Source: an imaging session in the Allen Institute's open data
# When the picture goes away: running gives deep visual cortex a second response

In this patch of mouse primary visual cortex, many of the busiest neurons do most of their firing while the screen is blank. Photographs flashed on and off for an hour. Of 193 excitatory cells, 57 were more active in the grey gaps than during the pictures, and they produced about half of all the activity in that hour.

The pictures pushed these cells down, and what they did next depended on the animal. While the mouse sat still, they crept back up. While it ran, they followed the picture's disappearance with a prompt response that often revealed which picture had just gone. The mouse split its hour almost evenly between running and sitting, so the same circuit can be seen working in both ways.

## The circuit and the experiment

Primary visual cortex receives the eye's signals through the thalamus, chiefly in layer 4. Layer 5, just beneath, combines input from across the cortical column and sends it to other cortical areas and to subcortical targets. The cells here lay 375 µm deep, probably near the top of layer 5, although depth alone cannot fix the layer. They carried the calcium indicator GCaMP6f, which brightens when a cell fires, and were imaged 31 times a second.

The mouse, a five-month-old female in the Allen Institute's Visual Behavior project, had learned to lick for water when a repeating image changed. On this day the spout was withdrawn and she only watched, free to run on a disc. The eight images were not those she had trained on, but she had seen them in four earlier sessions. Each appeared for 250 ms, followed by 500 ms of grey. The image changed 355 times, and 208 flashes were left out. Five minutes of grey came before and after, and a short film closed the session.

She ran during 45% of flashes, at a median 36 cm/s, and was still during 52%. Her pupil was 42% wider when she ran. Visual responses began 65–100 ms after image onset.

Below, "activity" means the summed size of detected calcium events. "Fluorescence" means the cell's brightness itself, which keeps small responses that event detection misses. "Neuropil" is the mesh of axons and dendrites between the cells. Ranges in brackets are 95% confidence intervals. All numbers come from this one session unless another study is named.

## 1. The cells divide the flash and the gap between them

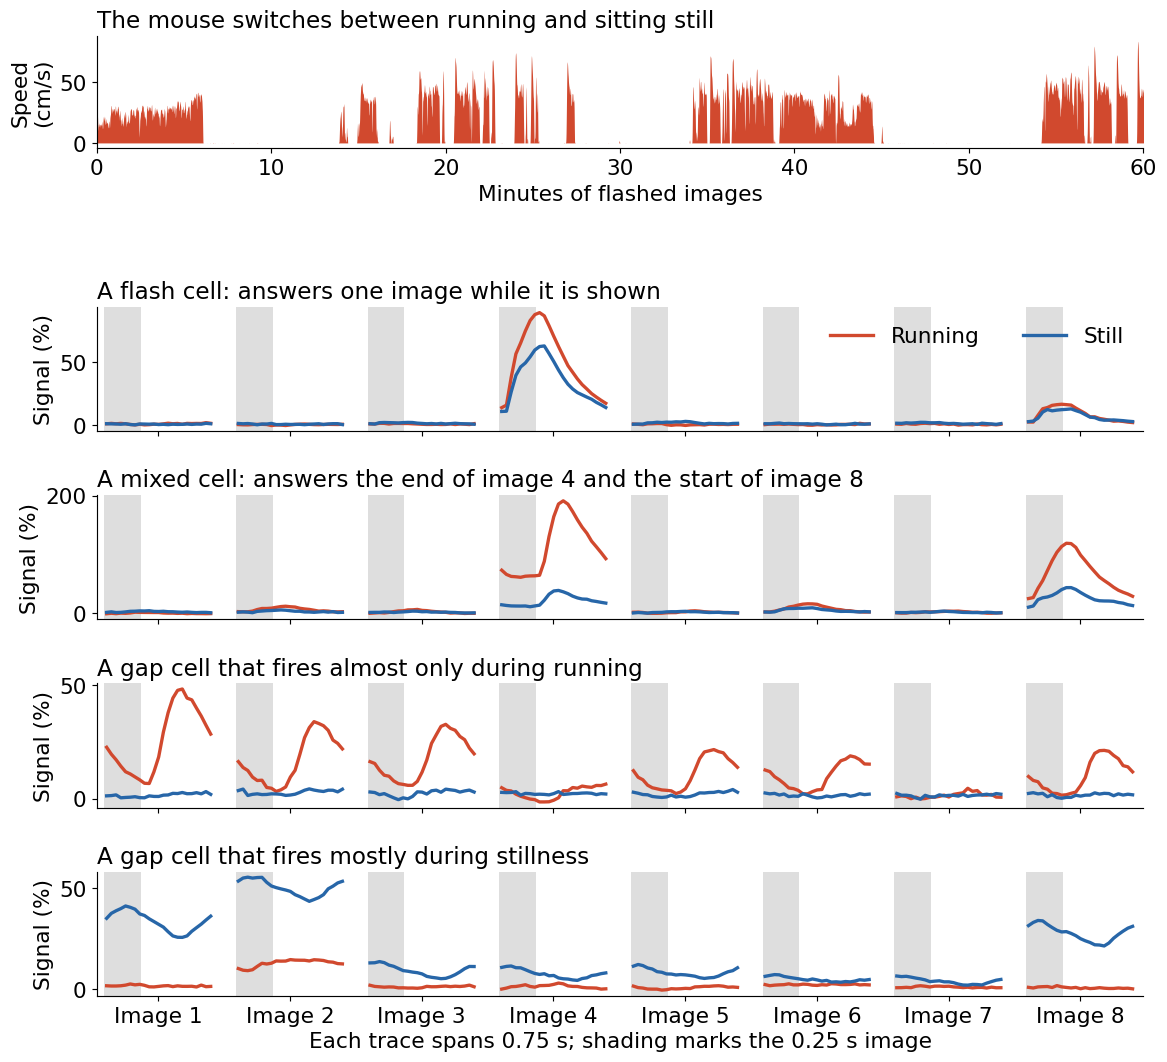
The figure shows the mouse's running and the average fluorescence of four clear example cells. Across the population, 91 "flash cells" were at least three times as active during the image as after it. The 57 "gap cells" were more active after it, and 45 mixed cells fell between. These names cut up a continuum, but a cell's place on it was dependable: the correlation was 0.94 between separate sets of trials and 0.82 between running and stillness. The kinds were intermingled in the tissue.

Flash cells were nearly silent without a picture. Gap cells kept firing on a plain grey screen, where the median one was eight times as active as the median flash cell. Over the hour of images, gap cells supplied 51% of all activity and the more numerous flash cells 32%. Two very busy gap cells only just favoured the gap, and the 41 that favoured it reliably supplied 34%.

A picture lowered the gap cells' activity to about 0.6 of their own average, in running and stillness alike. At the same moment in the cycle with the picture left out, they stayed at about 1.1. The likely explanation is that these cells sit near firing threshold and are held down by the inhibition each image recruits. Inhibitory cells were not recorded, so a withdrawal of excitation would fit as well.

## 2. Running turns a slow recovery into an offset response

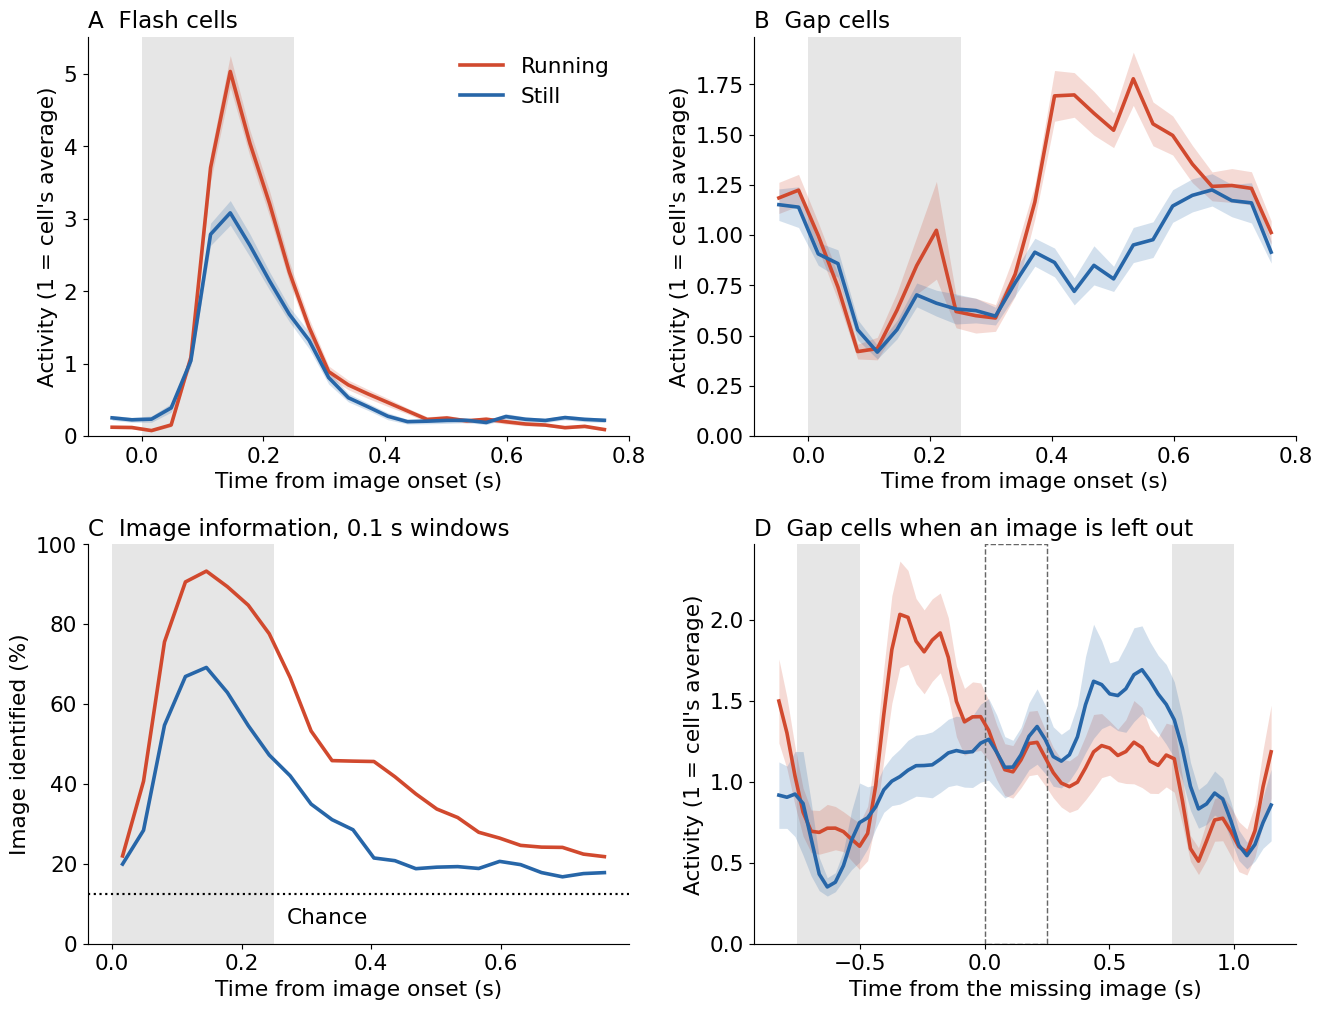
Flash cells kept the same time course in both states, peaking about 150 ms after image onset (panel A). Gap cells changed theirs (panel B). In the still mouse they climbed gradually and peaked about 400 ms after the image ended. In the running mouse they reached a higher level within about 150 ms and then declined.

From 100 to 300 ms after the image ended, gap cells, each scaled to its own average, were 1.8 times as active during running as during stillness (1.6–2.1). In the last 200 ms before the next response, the ratio was only 1.1 (1.0–1.3). Running therefore added activity mostly early in the gap. Of the 57 gap cells, 41 shifted their firing earlier.

The early increase remained 1.7-fold without the 16 most active cells. In fluorescence, with the neuropil's contribution strictly removed, it was 2.8-fold, against about 1.5-fold late in the gap, and appeared for all eight images.

Electrical recordings offer a probable mechanism. Horrocks, Rodrigues and Saleem (2024, Nature Communications) found that visual cortical neurons in stationary mice often dip below baseline when a stimulus ends, and that locomotion reduces or removes the dip. My guess is that the end of an image sends a signal to these cells in both states, and that in the still animal it arrives while the network is suppressed. Every image lasted the same time, so a delayed rebound from its onset would also fit.

## 3. The gap carries the image in a partly different code

Activity in the gap identified the preceding image on 52% of single flashes during running (48–54%) and 30% during stillness (28–32%). These scores come from a linear readout tested on trials it had not seen, and chance is 12.5%. During the image itself the scores were 96% and 75%. Panel C follows the information in shorter windows.

This was more than the fading glow of the first response. During running, gap cells alone scored 45% in the gap, and flash cells only 21%. A readout built for the flash response fell to 20% when applied to the gap. Fifty cells distinguished the images in both periods. Their gap preferences were repeatable, with a median correlation of 0.76 between sets of trials, yet correlated only 0.12 with their flash preferences. That median hides a split. About four cells in ten kept similar preferences, and 18 of the 50 had the same best image in both periods, where chance would give six.

The mixed cell in the first figure shows how the codes can differ: it answers the start of one picture and the end of another. A return to grey reverses the local brightness changes that the picture made. A cell excited by darkening at one spot should fire when a dark patch appears there, and also when a bright patch vanishes. That ordinary mechanism could produce the second code without any purposeful memory.

The advantage of running survived comparing flashes with matched eye position (53% against 30%), matched time in the session (47% against 28%) and matched sideways displacement of the brain (53% against 31%). It also survived matching pupil size (49% against 29%), although only 224 flashes per state could be matched, many of the still ones just after a run. A wide pupil alone was not enough.

When a flash was left out, gap cells simply carried on, with no sharp response at the moment it was due (panel D). Flash cells stayed nearly silent. In the running mouse, activity 0.6–0.8 s after the last image ended still identified it on 29% of 84 omissions, well above chance. In the still mouse the score was about 20%, only a little above chance. Nitzan and Buzsáki (2025, Science Advances) likewise found that visual cortical neurons ramp through omissions without marking them. Here the ramp was mainly a feature of stillness.

## 4. Running favours a few cells and their best images

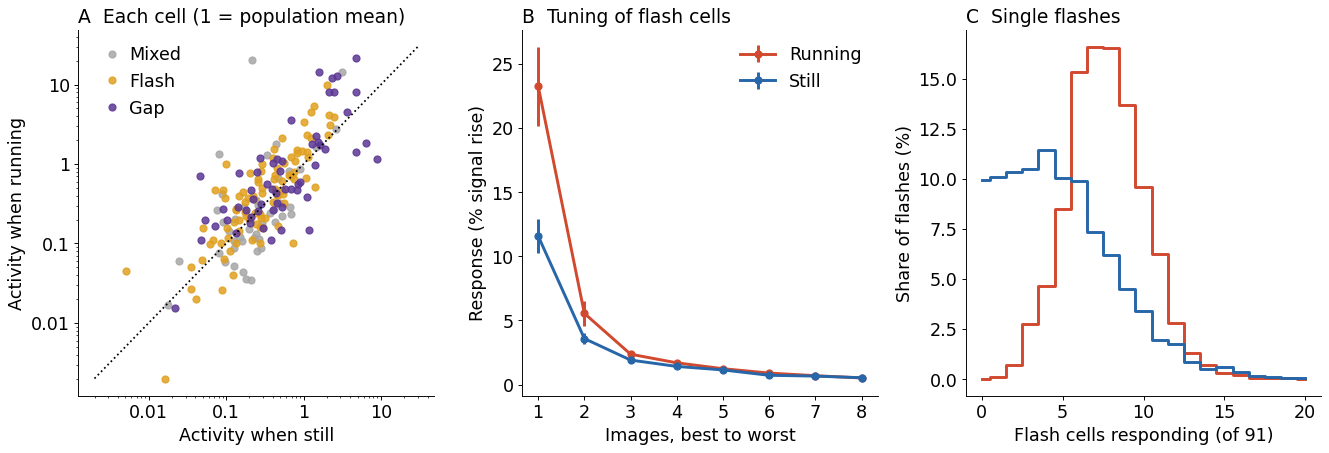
Total activity was 1.9 times higher during running, but the median cell gained only 1.2-fold (panel A). Ten cells, picked in one half of the session, accounted for 80% of the net increase in the other half. Running significantly raised the activity of 73 cells and lowered that of 28, where about five of each would be expected by chance. Some gap cells worked almost exclusively in one state, as the lower two examples in the first figure show.

Within a cell, running favoured the strongest response (panel B). Among the 84 flash cells that distinguished the images, the mean fluorescence response to the best image doubled, from 12% to 23%. The response to the second-best image rose about 1.5-fold and that to the third 1.2-fold. Responses to the four worst were barely measurable in either state.

Locomotion is well known to strengthen visual responses in mice. One proposed route runs through VIP interneurons, which inhibit other inhibitory cells. That account is incomplete, because all three major interneuron classes can become more active when a mouse runs during visual stimulation (Pakan and colleagues, 2016, eLife). Extra excitation together with extra inhibition would fit this patch, where some cells gain greatly and others lose. Bursts of spikes produce disproportionately large calcium signals, so the inequality may be smaller in spikes.

## 5. In stillness, about one flash in ten draws only a faint response

Running also made the population dependable (panel C). During running, an average of 7.7 flash cells gave a clear fluorescence response to each image, and none of the 2,055 flashes went unanswered. During stillness the average was 4.8, and on 235 of 2,367 flashes, or 10%, not one of the 91 flash cells responded clearly. A looser or stricter standard for "clear" gives 5% to 19%. The picture mattered too: the least effective image went unanswered on 31% of its showings, the others on 4–13%.

Weaker responses alone do not explain this. Had the cells failed independently at their own rates, only about 1% of flashes would have gone unanswered. They failed together, and the neuropil failed with them: it brightened by 2.5% on answered flashes and dimmed by 0.5% on the others. Event detection gave the same contrast, with 19% of flashes unanswered in stillness and 1% in running.

The picture nonetheless reached the cortex. On these flashes, cells viewing their best image still gave about a fifth of their usual response. The population's fluorescence identified the image 37% of the time, three times chance, against over 90% on answered flashes.

Only about 1% of the lapses coincided with a blink or lost eye tracking, and the pupil was the same size as on answered flashes. They were brief, as four times in five the next flash was answered. The still cortex could also respond as broadly as the running one, since the two distributions have similar upper tails.

Resting cortex is known to pass through short, shared periods of low excitability, and an image arriving in one might fail to ignite the network. That remains a guess here. The neuropil's level just before a flash predicted the response only weakly, with a correlation of 0.12.

## 6. The code is sparse and holds steady for the hour

A flash drew a clear response from about 5% of all cells during running and 3% during stillness. Even its best image drove the median selective flash cell on only 48% of showings during running and 24% during stillness. These are lower bounds, because isolated spikes can escape detection.

The median cell produced about four calcium transients a minute, and nine cells in ten fell between 1 and 14. Sizes were very unequal: the largest tenth of all transients carried 53% of the activity. Sixteen cells, eleven of them gap cells, produced half of the total.

Few cells were indifferent to vision. In all, 171 of the 193 distinguished the images during the flash or the gap. Of the remaining 22, twelve responded repeatably to the closing film.

Preferences showed almost no drift. Of the 84 selective flash cells, 72 had the same best image in the first and second half hours, against 74 for interleaved trials. Only about 61 kept their best image between running and stillness, but the eye pointed differently in the two states, moving the picture on the retina. With eye position matched, about 67 kept it, as many as within stillness. Between two eye positions in the still mouse, only about 52 did.

Each cell's liking for running was stable too, with a correlation of 0.81 between halves. This suggests that a cell's connections and the part of the picture it sees set what it prefers, while state mostly sets whether and how strongly it answers.

## 7. Responses shrink as an image repeats

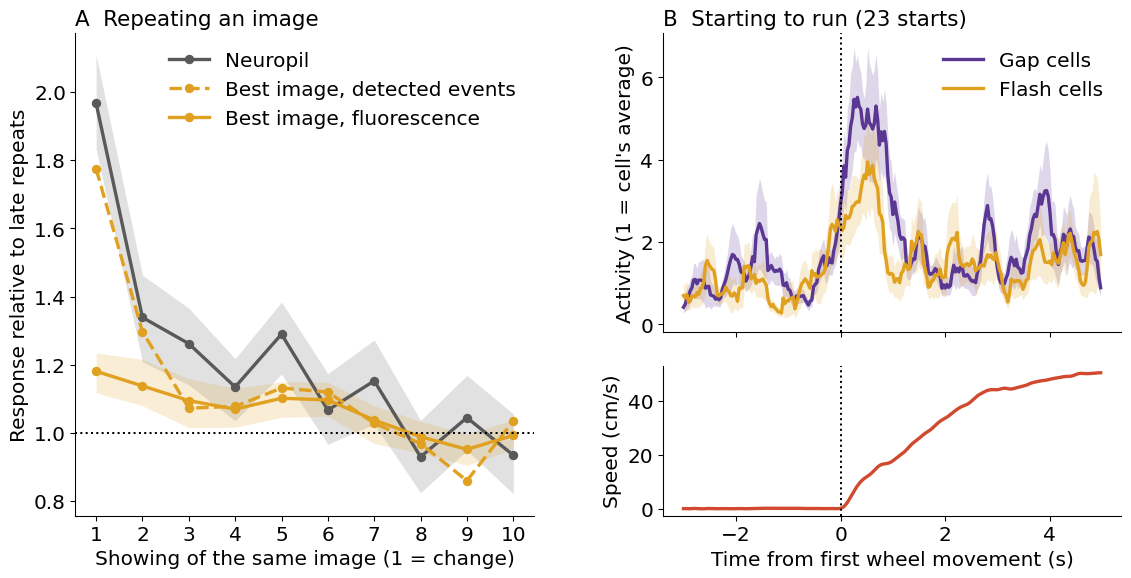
A changed image evoked a larger response than a repeated one, even with no reward at stake (panel A). The neuropil's response to a change was twice its response to the fifth and later showings, and most of that excess had gone by the second showing.

Flash cells viewing their best image looked more persistent in fluorescence. Allowing for calcium left from the previous flash, their response to the first showing was 1.18 times that to late repeats (1.12–1.24), and it declined gradually over several seconds. A change also recruited about a third more cells across the population: 12.3 against 9.4 during running, and 8.4 against 6.3 during stillness. Running thus doubled the best responses while leaving the relative advantage of a change about the same.

The size of this adaptation is uncertain. Without the allowance for leftover calcium, the ratio was about 1.3. Detected events put it at 1.8 for the same cells, close to the neuropil's, partly because they miss small repeated responses that are visible in fluorescence.

After an omitted flash, best-image responses recovered to 1.3 times the late-repeat level in stillness and 1.1 times in running. That difference between states was marginal, and the neuropil did not share it.

Synapses that weaken with use and recover with rest could explain both effects. Hu and colleagues (2021, PLoS Computational Biology) found that such a model matched neurons and behaviour in this task better than one based on persistent firing. The fading trace in the gap shows that some information nonetheless survives in firing.

## 8. Cells surge as a run begins, with little warning

The mouse made 23 clean starts from rest (panel B). Between 1 s and a quarter of a second before the disc moved, the cells were at their resting level. A rise in the last quarter second was inconsistent across starts. The neuropil brightened by about 1.4% in the preceding half second, but the brain also began to shift then, so this may reflect a change of posture.

In the first 0.75 s of movement, activity rose from 0.9 to 3.5 times the cells' average, increasing on 22 of the 23 starts. Gap cells reached 4.6 times their average and flash cells about 3.2. Five to eight seconds later activity was back to 1.2, and fluorescence had lost just over half its rise, although the mouse was by then running at over 40 cm/s. The surge marked the transition and did not track speed.

The eye moved in the same direction at nearly every start, which would sweep the scene across the retina. During the images, 72 eye movements without a start were themselves followed by a rise to 2.5 times average activity. Yet the surge also occurred at all five starts on a grey screen. A signal related to body movement, eye movement or arousal probably reaches the cortex, although the screen's edges remained visible and a visual contribution cannot be excluded.

## What this patch of cortex does

In the running mouse, this circuit reports each picture twice, once as it appears and once, less accurately, as it goes, relying largely on different cells. In the still mouse, the first report is weaker and sometimes barely detectable, and the second shrinks to a slow and less informative recovery. Cells downstream would receive a differently timed message about the same scene.

This is one plane in one animal on one day. Running, arousal and posture changed together and cannot be fully separated, and movement of the brain in depth was not measured. Because the mouse had no task, the session cannot say whether she noticed the flashes these cells barely answered, or whether the signal in the gap ever helps her detect a change.

